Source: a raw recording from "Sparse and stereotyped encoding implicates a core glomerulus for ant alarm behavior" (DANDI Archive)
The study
The authors image odour-evoked calcium signals in the antennal lobe, the brain's first smell centre, of living clonal raider ants (Ooceraea biroi). They give alarm pheromones, general odorants or paraffin oil (negative control), and ask how alarm pheromones are represented across glomeruli and how alike this is between individuals.

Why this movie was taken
It is one of many trials, in the unilateral alarm pheromone set; nobody selected it, so it may be uneventful. A worker 92-99 days into adulthood received 48% 4-methyl-3-heptanone from 2.3 to 7.3 s. Olfactory sensory neurons express GCaMP6s (ObirOrco-QF2, 15xQUAS-GCaMP6s), brighter when calcium rises. Right antennal lobe, two-photon; nominally up is lateral and right anterior, but the picture may be rotated or mirrored. Left panel: fluorescence, dim planes brightened, fixed contrast. Right panel: largest dF/F among planes against the first two volumes, black 0% or less to white +150%; falls are not shown. Both are maximum projections of 8 of 33 planes, 15 µm apart, 35-140 µm deep, so depth is lost. 40 volumes, about 1.2 s apart, 0-47.18 s; 0.385 µm per pixel. Sideways shifts were corrected, but bleaching and depth drift were not; movement can cause speckle, patches or bright edges in the right panel.

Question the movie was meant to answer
Does fluorescence in the antennal lobe change around the odour pulse and, if so, where, when and for how long, and can it be told from movement or drift?

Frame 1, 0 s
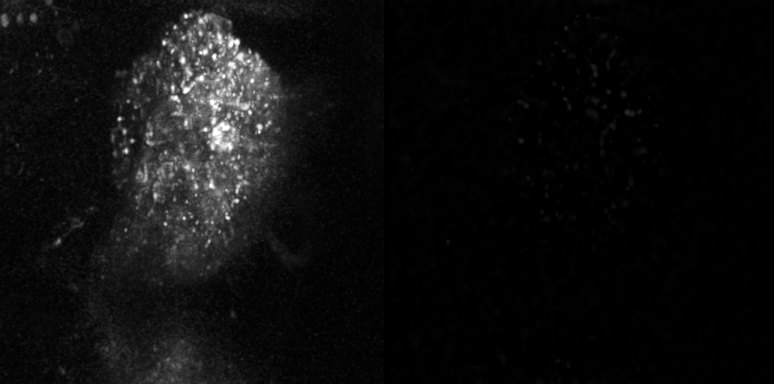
The antennal lobe is at rest, about two seconds before the pheromone arrives. Olfactory sensory neurons in the antenna send their axons here, and in insects generally those sharing an odorant receptor converge on the same glomerulus, where they synapse onto projection neurons and local interneurons. Clonal raider ants have roughly 500 glomeruli. Only sensory neurons using the co-receptor Orco carry GCaMP6s, so the signal reports presynaptic calcium; the postsynaptic partners are not labelled. When odorant opens receptor-Orco channels, spikes travel to the terminals, calcium enters through voltage-gated channels, and GCaMP6s brightens, decaying over seconds. The experiment asks which glomeruli 4-methyl-3-heptanone recruits: a few dedicated ones, or many.

Resting fluorescence fills an oval neuropil packed with bright dots and short strands, probably axon bundles and swollen terminals, with one brighter cluster near its centre. This brightness mixes indicator amount, axon density and resting calcium, so it does not mark a glomerulus as active. The dF/F map is nearly black, as it must be in a baseline volume; its faint scattered specks follow the puncta rather than filling a glomerulus, which suits slight movement or noise better than coordinated firing. A real response should fill a compact, glomerulus-sized patch after 2.3 s and then fade.

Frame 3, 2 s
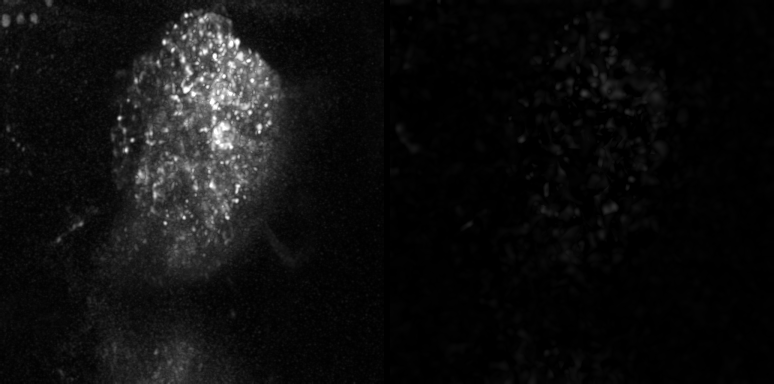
The sensory terminals show no clear odour response yet, although this volume falls almost exactly at valve opening (2.3 s). Vapour must still reach the antenna, and receptor current, spikes and GCaMP6s binding each add some delay, so at most the first moments of a response could be caught here.

The dF/F map does rise after staying almost black at 1 s, but the gain is weak and scattered across the lobe as specks and small blurs, with no glomerulus standing out. Brain movement explains this best: the strand outside the lobe sharpens and also appears in the map, as does an arc well away from the neuropil, while the bright central cluster loses about 5% of its resting fluorescence. A small shift in depth would do all of this. This is also the first volume outside the baseline, so more speckle is expected. A faint, smoother haze toward one flank could be early calcium entry; it would need to strengthen in place to count.

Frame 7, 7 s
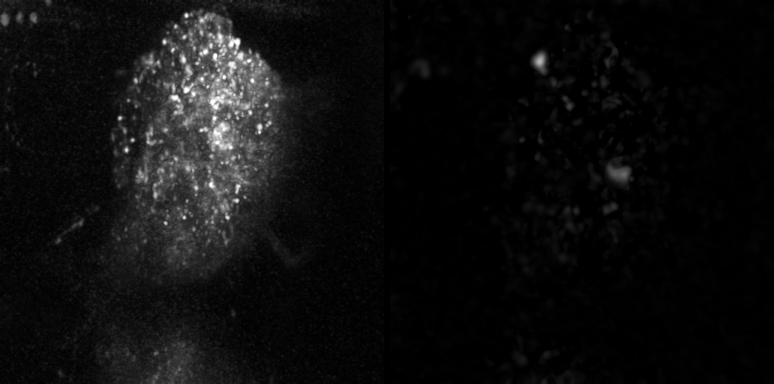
Two small groups of sensory terminals appear to be answering the pheromone. At the lobe's margin a compact patch emerges by 5 s and strengthens through 6 and 7 s, its raw fluorescence roughly doubling. A second rises from a faint trace at 6 s to a clear patch at 7 s, inside the lobe near the bright central cluster. Each is about the size of a small glomerulus or part of one, smooth and fixed in place, as expected if axons sharing a receptor are firing and loading their terminals with calcium. The second group's later rise may reflect lower sensitivity or slower recruitment.

Most of the lobe shows only weak speckle, so visible recruitment is sparse so far. A spot present since 2 s, before odour could act, barely changes, and a patch outside the neuropil peaks at 5 s then fades; both are better explained by movement. The flank haze noted at 2 s has also weakened, arguing against early calcium entry. Decay after valve closure (7.3 s) would strengthen the odour reading.

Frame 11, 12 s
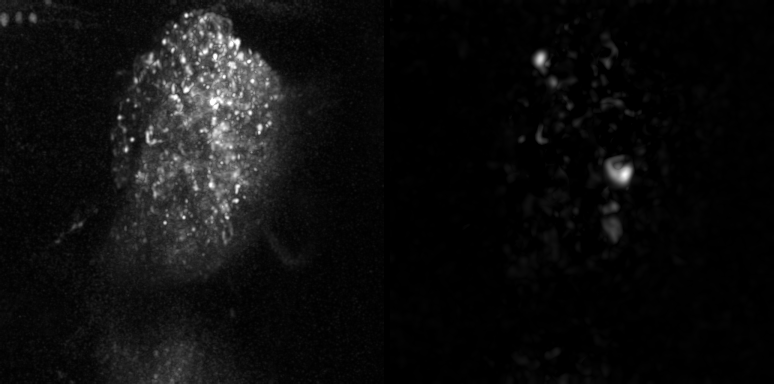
The sensory terminals keep their calcium high after the valve closes at 7.3 s, and recruitment widens slightly. The inner group brightens sharply by 8 s, gains a little more by 10 s, then stays near plateau through 12 s, overtaking the marginal group, which holds nearly steady. A weaker spot appears beside the marginal group at 8 s, and a faint elongated patch beyond the inner one strengthens by 10 to 11 s; both are possible additional glomeruli.

The decay predicted earlier has not come. GCaMP6s unbinding alone should not hold a plateau for almost five seconds, so pheromone lingering at the antenna or continued sensory firing is probably sustaining calcium entry. The inner group's crescent shape may reflect terminals concentrated toward one side of its glomerulus.

Slow depth drift remains a rival: the bright central cluster dims while an L-shaped strand sharpens and enters the map. Drift less readily explains the smooth, stationary main patches, but could contribute to the fainter ones.

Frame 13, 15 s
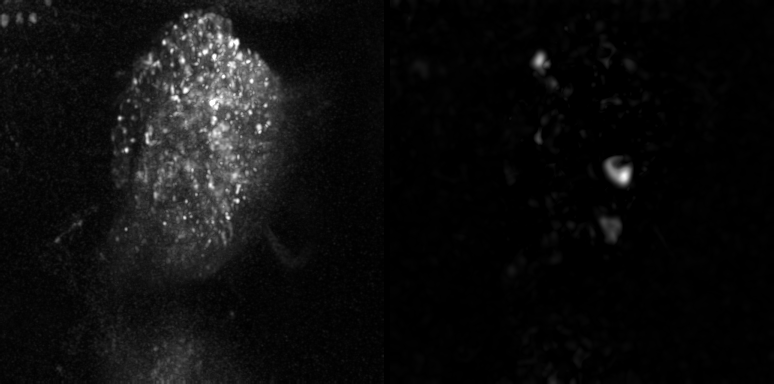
The inner group of sensory terminals stays strongly loaded with calcium almost eight seconds after the valve closes, while the marginal group begins to weaken. Both hold steady to 13 s; by 15 s the marginal patch is dimmer and notched and its neighbouring spot fainter, but the inner crescent keeps its brightness and place. If real, the difference suggests that these sensory neurons stop firing at different times, perhaps because the higher-sensitivity receptors keep responding to residual pheromone.

The marginal decline is not yet secure, because the lobe appears to shift in depth between 13 and 15 s: the L-shaped strand blurs and shrinks in the map, and the fine axon texture changes across the neuropil. Much of the speckle falls at the same time, supporting its reading as movement. The faint patch beyond the inner group survives this shift, so it is now a better candidate for a third responding glomerulus. Its small companion vanishes with the shift; that companion is the spot that has been there since 2 s, before odour could act, so it is probably displaced axons.

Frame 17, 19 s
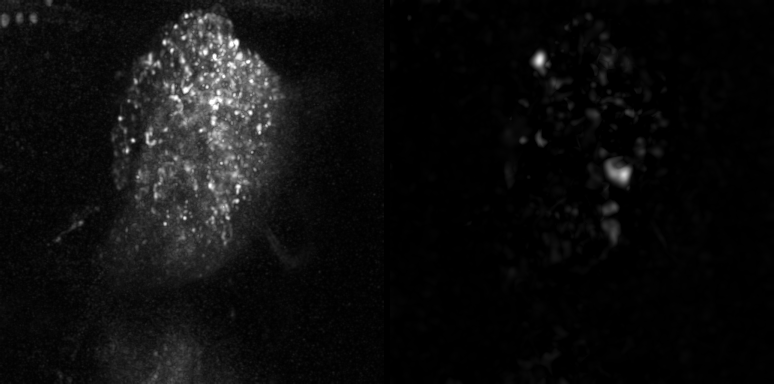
The two main groups of sensory terminals still hold high calcium about twelve seconds after the valve closes, so no clear recovery to rest has begun. The marginal group regains brightness by 18 to 19 s, so its weakening at 15 s was probably depth movement rather than firing that had stopped; the idea that the two groups switch off at different times loses its support.

The inner group is now slightly dimmer at its bright edge, while its hollow side fills in a little. This could be the first slow decay of calcium, but the step comes at 17 s, just as speckle returns across the lobe and the axon texture changes, so a depth shift is equally likely.

The small companion of the third patch also reappears abruptly at 17 s, after being absent at 15 and 16 s. A glomerulus would not normally switch back on this late without new odour, so its visibility probably follows brain position, whether or not its terminals are active.

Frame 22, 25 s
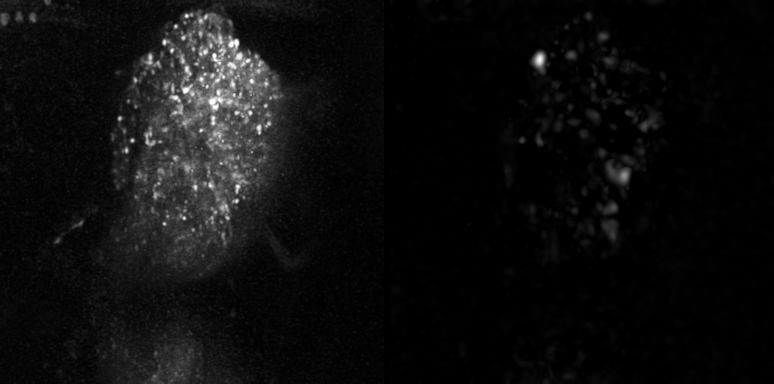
The inner group of sensory terminals is losing calcium, while the marginal group stays loaded almost eighteen seconds after the valve closes. The inner crescent dims gradually from 19 to 25 s without moving, and by 25 s it is down to about half its peak; the third patch also fades slightly. This gradual decline resembles calcium clearance more than the single step at 17 s did. It is much slower than GCaMP6s unbinding alone, so firing is probably tapering as pheromone leaves the antenna. The marginal group barely changes, so bleaching shared across the lobe does not easily explain the difference. Its receptors may respond to lower concentrations and keep firing on residual vapour, the reverse of the order suggested at 15 s.

Depth drift still limits this reading: by 24 s weak speckle thickens across the lobe, with a hazy patch near the flank by 25 s, while the axon texture shifts. The third patch's small companion does not fade with it, as expected if that spot reflects displaced axons. No new compact glomerulus joins convincingly, so recruitment remains sparse.

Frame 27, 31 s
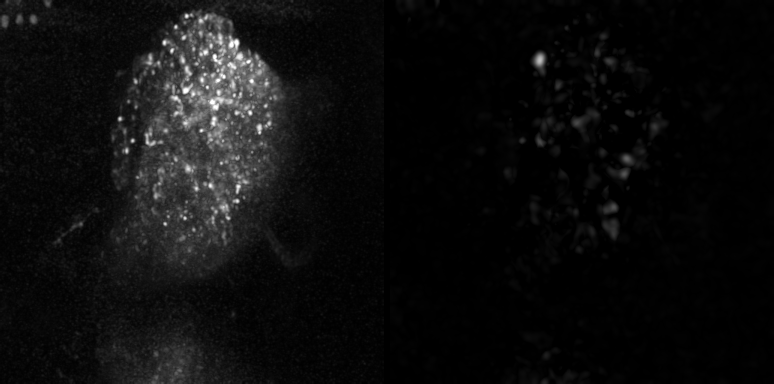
The inner group of sensory terminals has now lost most of its calcium signal, whereas the marginal group stays loaded more than twenty seconds after the valve closes. The inner crescent fades over successive volumes from 25 to 31 s to about a quarter of its peak, until its remnant is hardly stronger than the surrounding speckle. The marginal patch is as bright as ever at 28 s, falls by nearly half within two volumes, then partly regains brightness at 31 s without moving. Speckle across the lobe drops and returns in the same volumes, so a depth shift explains this dip better than neurons that stopped firing. The difference between the groups supports the idea that the marginal neurons fire longer as pheromone clears, perhaps because their receptors are more sensitive, though slower calcium extrusion is possible.

The third patch now fades only slowly. The bright central cluster, dimming steadily since the start, has lost over 40% of its displayed brightness while the whole lobe has lost only about a tenth, so shared bleaching cannot explain it; drift or falling calcium could. A small spot strengthens beside the inner crescent from 28 to 30 s, as its neighbour fades; without new odour, displaced axons explain it better than recruitment.

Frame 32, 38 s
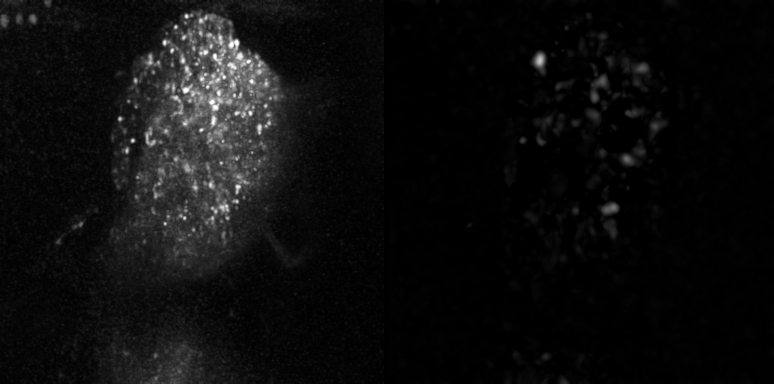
The inner group of sensory terminals has lost nearly all its calcium signal, whereas the marginal group remains loaded about thirty seconds after the valve closes. The inner remnant weakens through 35 to 36 s, and no patch distinct from the speckle is left by 38 s. The marginal patch stays compact, fixed and about equally bright throughout, somewhat below its level at 28 s, so no steady recovery has begun. Residual vapour acting on sensitive receptors could sustain firing, but so long a plateau may also include a lasting depth shift.

Toward one end of the lobe, a curved patch and others near the edge emerge at 34 to 36 s and persist. Delayed recruitment is unlikely without new odour; they appear together with an arc along the lobe's edge while axon texture changes, so movement explains them better. The third patch fades into the speckle while its companion strengthens; the opposite directions fit a weak response ending in the former and displaced axons in the latter.

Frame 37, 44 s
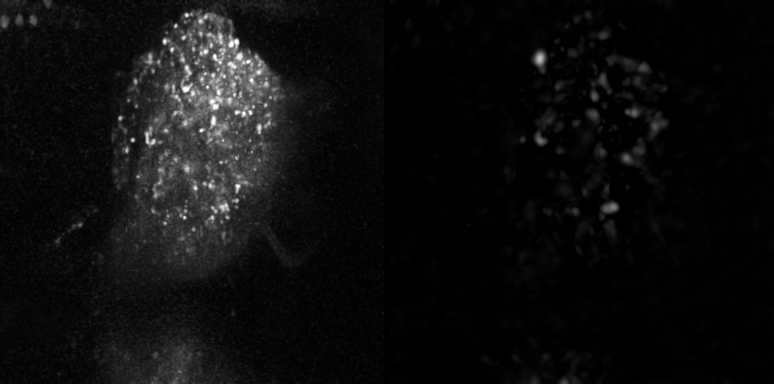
The sensory terminals show no new odour response and little further recovery. The inner group stays indistinguishable from the surrounding speckle, as expected if its neurons have stopped driving calcium entry. The marginal group remains compact, fixed and almost as bright about 36 seconds after the valve closes. Its early onset during the pulse still favours odour-driven calcium, but a plateau this flat is hard to explain by fading vapour alone. Sustained firing, slow calcium clearance and a lasting depth offset are all possible, and these volumes alone cannot separate them.

The lobe probably shifts slightly in depth again: the L-shaped strand sharpens and strengthens in the map as a small hook from 40 s. The curved patch near the lobe's end and those near its edge persist with only flicker, which suits displaced axons better than a transient response. The third patch stays at or below speckle level, as a finished weak response would, while its companion holds, probably as displaced axons.

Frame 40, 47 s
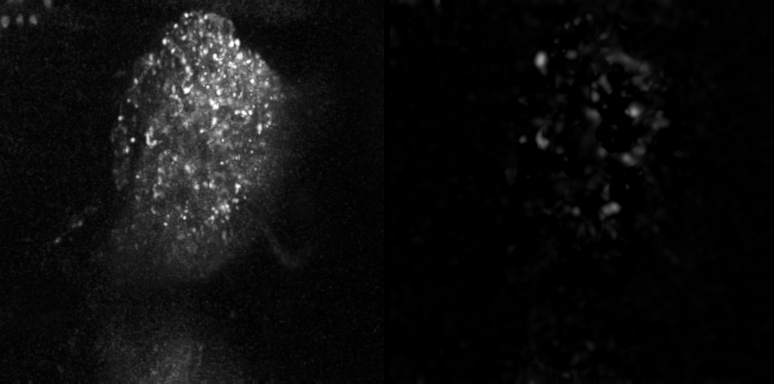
The sensory terminals end the recording without fully returning to baseline and without any new odour response. The marginal group stays compact, fixed and nearly as bright to 46 s, then loses about a fifth in the last volume as the axon texture shifts; the inner group does not reappear, and the third patch stays lost in the speckle while its companion holds. A spot between the faded central cluster and the flank, building over the last ten seconds, peaks at 46 s and then eases, while a diffuse band near the lobe's end is clearest at 47 s; with no new odour, both fit axons moving into the imaged planes.

Overall, the inner group gives the best evidence for pheromone-driven calcium: it rises during the pulse, stays in place and fades over about 30 seconds. The marginal group probably responded too, with calcium that outlasts the recording. Its neighbouring spot and the third patch rose after the valve closed and faded, so they are weaker candidates. Presynaptic recruitment therefore looks sparse in this trial: two likely glomeruli and two possible ones in the planes shown.

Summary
Olfactory sensory neurons carry odour signals from the antenna to glomeruli, where firing lets calcium into their terminals and GCaMP6s brightens. At rest (0-1 s) the dF/F map was nearly black; scattered specks at 2 s probably came from movement. During the pheromone pulse, a group of terminals at the lobe's margin brightened by 5 s, and an inner group followed at 6-7 s. The inner group became strongest, held near its peak from 11 to 16 s, fell to half by about 25 s and was lost in the speckle by 38 s. The marginal group stayed loaded to 47 s; its dips at 15, 30 and 47 s came with shifts of the brain. A spot beside the marginal group and a weaker third patch rose at 8-10 s and faded, the spot by about 25 s, the patch by 38 s. The patch's small companion was present from 2 s, so it is probably displaced axons. Late patches from 34 s probably are too, because they appeared without new odour and while axon texture changed.

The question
Largely answered. Two compact groups, about 4 and 6 µm wide at half height and probably two glomeruli, rose during the pulse (5-8 s). The inner one is convincing within this trial: fixed, strong, then gone after about 30 seconds. The marginal one's lack of recovery would alone leave a depth offset possible, but in a repeat in this ant matching patches behaved alike, the marginal lasting and the inner fading, and another ant showed a similar pair; with 6-methyl-5-hepten-2-one in this ant neither patch rose. Pheromone-driven calcium is therefore much likelier than drift. The neighbouring spot also rose and faded in the repeat; the third patch was only faint there and stays doubtful. The late patches near the lobe's end did not recur, which suits movement. Sparse recruitment agrees with two-month-old ants, in which this ketone activated a median of two glomeruli (PMC11265976). No paraffin-oil trial was compared, and 8 of 33 planes cannot count every responder.

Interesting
1. The inner group starts later and fades, while the marginal persists for 40 seconds after the valve closes. Receptors may differ in sensitivity or terminals in calcium clearance; lingering vapour must outlast the constant airflow the same lab describes (PMC11265976). In flies, terminal calcium stays sustained during odour even where antennal firing adapts (PMC6581506). Good confidence in the difference, low in the cause. Test with a concentration series, measured vapour at the antenna and antennal recordings.

2. The inner response is a crescent around a weaker hollow, deepest at 15 s and shallower at 12 and 19 s, so its shape partly follows brain position; in the repeat the patch looked rounder. Terminals may occupy one side of the glomerulus. Low confidence. Test with single-plane imaging and synaptic labelling.

3. The bright central cluster loses over 40% of its displayed brightness by about 30 s, while the lobe loses a tenth. The repeat shows the same fade, yet with 6-methyl-5-hepten-2-one the cluster dips and then brightens from about 8 s. Suppression of terminal calcium by this ketone, perhaps through presynaptic inhibition, is possible, but the dimming starts at 2 s, before odour could act, so drift, bleaching or decaying resting activity must contribute. Low confidence. Test with signed dF/F in every plane, paraffin-oil trials and GABA-receptor blockers.

